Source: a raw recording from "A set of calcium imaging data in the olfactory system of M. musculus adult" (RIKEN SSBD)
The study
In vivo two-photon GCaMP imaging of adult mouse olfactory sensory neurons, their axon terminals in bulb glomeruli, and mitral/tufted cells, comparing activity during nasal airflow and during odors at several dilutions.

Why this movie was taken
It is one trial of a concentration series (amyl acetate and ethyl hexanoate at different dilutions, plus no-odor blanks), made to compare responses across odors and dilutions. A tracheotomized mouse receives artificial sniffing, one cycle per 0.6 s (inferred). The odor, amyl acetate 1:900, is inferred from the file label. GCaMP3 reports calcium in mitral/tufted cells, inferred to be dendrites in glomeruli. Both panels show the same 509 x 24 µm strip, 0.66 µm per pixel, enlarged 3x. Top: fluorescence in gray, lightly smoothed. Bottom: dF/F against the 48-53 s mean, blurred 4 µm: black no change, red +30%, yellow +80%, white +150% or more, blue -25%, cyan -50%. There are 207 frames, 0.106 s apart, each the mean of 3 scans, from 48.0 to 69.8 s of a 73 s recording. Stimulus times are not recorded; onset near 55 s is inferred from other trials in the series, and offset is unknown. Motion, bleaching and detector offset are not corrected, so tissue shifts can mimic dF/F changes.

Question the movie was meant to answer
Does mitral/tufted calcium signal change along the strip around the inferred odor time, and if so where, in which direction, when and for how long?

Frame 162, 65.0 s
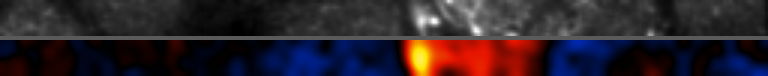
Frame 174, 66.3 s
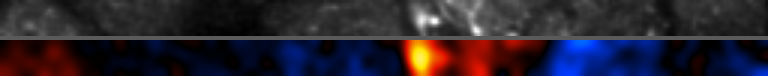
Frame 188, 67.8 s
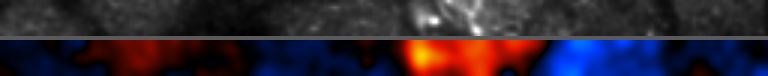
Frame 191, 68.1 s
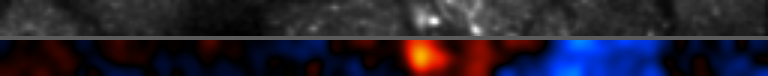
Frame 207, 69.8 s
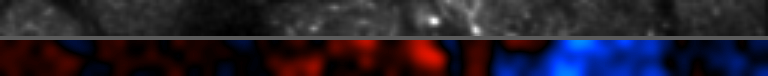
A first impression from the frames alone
A weakly odor-excited patch reverses to deep suppression seconds after the probable odor end, and the suppression keeps growing. Frames: these tufts are raised about 20-45% during odor, cross below their mean near 64.6 s, reach about -25% and do not recover by 69.8 s. The notes record that this patch had the strongest airflow rhythm before odor and has almost none now. The low signal stops at the narrow gap before the far-end glomerulus. Simple lateral inhibition scaled to the neighbour's activity does not fit, because the dip deepens while the neighbour's drive wanes. Inference: delayed loss of sensory input, presynaptic suppression or slow intrinsic after-hyperpolarization. Rival: the brightest strands in the patch fade in the gray image, so a local depth shift could add to the dip. The lost rhythm and the notes' unchanged no-odor trial argue against that as the whole cause.

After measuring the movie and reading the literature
A weakly excited smell patch dips afterwards
In one mouse, a weakly odor-excited patch of the smell centre dropped below its resting signal and lost some or nearly all of its airflow rhythm in both trials of the odor that excited it, but not in three trials that did not.

The cause of this dip cannot be tested in these movies: there is no sensory-axon signal, repeat trial or reference dye. What can be said is this.

A patch of mitral/tufted dendrites in one mouse is mildly excited by amyl acetate and then falls below its resting signal. It crosses rest at about 64.6 s and settles near -34% in the gray panel (about -20% in the offset-diluted dF/F panel), below every pre-odor frame. It levels off from about 67.5-68 s, so the first reader's 'keeps growing' is not right.

The dip appears in 2 of 2 trials that excited the patch and 0 of 3 that did not. In the three others the patch's airflow rhythm persists. With ethyl hexanoate the excited bright-dendrite glomerulus dips instead, in both trials. Since the dip changes place with the odor and registration is stable, depth shift, bleaching and a local fault are unlikely as whole causes. Strong drive of the neighbour by ethyl hexanoate leaves no late dip in the patch, so inhibition from that neighbour alone does not suffice.

The patch's 1.67 Hz airflow rhythm also falls, to a tenth of its earlier size in the 1:900 trial and about half in 1:8100. In 1:900 it halves at 60.7 s, while the mean is still 40% above rest. In 1:8100 the order is reversed: the mean goes below rest at 60.0 s and the rhythm halves at 63.1 s. An injected rhythm is recovered accurately in the late window, so the loss in 1:900 is not a failure of the measurement.

I infer a temporary loss of the patch's own airflow-driven excitation (about 45%). Much speaks against making this general. Only 4 of 15 excited region-trials dip below -8%, against 1 of 15 unexcited. Excitation does not predict the dip (rho 0.10). The far end loses rhythm in two trials without much excitation, the bright-dendrite glomerulus gains rhythm after amyl acetate, and in one ethyl hexanoate trial it dips with its small rhythm unchanged. Terminal inhibition, an intrinsic mitral/tufted change and wider lateral inhibition remain open.

Averaging three scans cannot erase a 0.6 s rhythm that survives next door in the same frames; the black level affects the depth, not the sign. The excerpt hides recovery.

The nearest paper opened, PMC8059884, reports tonic uncoupled glutamate, adaptation and below-baseline suppression, and resting activity is known to depend on airflow. What is left is a seconds-long post-odor dip with reduced airflow rhythm in one patch. The probable source paper could not be read and may plot it. I score it as a new case of a known kind.

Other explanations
1. Presynaptic or periglomerular inhibition within the glomerulus (18%). FOR: would cut both mean and rhythm. AGAINST: seconds-long without recovery in 1:900; untested.
2. Intrinsic mitral/tufted after-hyperpolarization (17%). FOR: follows own excitation, and in 1:8100 the mean falls before the rhythm. AGAINST: in 1:900 the rhythm halves while the mean is +40%; more strongly excited glomeruli dip less.
3. Lateral or granule-cell inhibition, including from regions outside the strip (13%). FOR: the patch is at about -5% during ethyl hexanoate with its neighbour at +110%; the far end loses its rhythm without excitation. AGAINST: that drive from the visible neighbour leaves no late patch dip.
4. Depth shift or bleaching (3%). AGAINST: stable image and flat distant regions, and the dip is odor-specific. A small share is not excluded.
5. Respiration or airflow change (2%). AGAINST: neighbour rhythm 13% at the same time.
6. Slow indicator decay (2%). AGAINST: goes below baseline; tau 2.7 s against 0.6-1.2 s in other offset falls.
PROCESSING: averaging 3 scans (0.106 s) cannot remove a 0.6 s rhythm, which survives in the neighbour in the same frames. Smoothing and gamma are the same throughout. The choice of 48-53 s baseline and black level affects percent depth, not sign. The excerpt ends at 69.8 of 73 s, so recovery is unseen; other trials of the series were not available.

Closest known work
NEAREST OPENED: PMC8059884, glutamate imaging on mitral/tufted dendrites. SAME: tonic glutamate without breathing coupling, concentration-dependent adaptation, biphasic responses in 3.5% of glomerulus-odor pairs, suppressed mitral/tufted calcium often with glutamate below baseline, possibly from sensory adaptation. DIFFERS, what is left as new: suppression was scored only to 500 ms after offset; here a glomerular patch dips for seconds after odor with reduction of its airflow rhythm (2 of 2 trials).
PMC4585128 (opened): 30 s odor reduces later odor responses for minutes, peripherally; no test of resting airflow signal in passages read.
PMC13116878 (opened): resting glomerular activity depends partly on airflow; nose plugging lowers it. No post-odor dip in passages read.
PMC4219419 (opened): off responses in some mitral cells, none in external tufted cells.
PMC8369031 (opened) cites the odor-afterimage study PMC3761593, not available. PMC6397952 (opened): single-sniff decrement coding. PMC8127944 (opened): nothing matching in passages read.

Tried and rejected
Rejected as whole causes: depth or lateral shift, bleaching, indicator floor and saturation, lateral inhibition from the bright-dendrite glomerulus alone. Rejected claims: continued growth of the dip (plateau); 'rhythm always fails before the mean' (1 of 2); 'every excited glomerulus dips' (4 of 15); 'more excitation, deeper dip' (rho 0.10 among excited); within-patch proportionality of dip and rhythm. Not runnable here: sensory-axon or glutamate imaging, repeats, reference dye, longer recording. Limits: stimulus times inferred, 8-bit display-scaled data, one mouse.

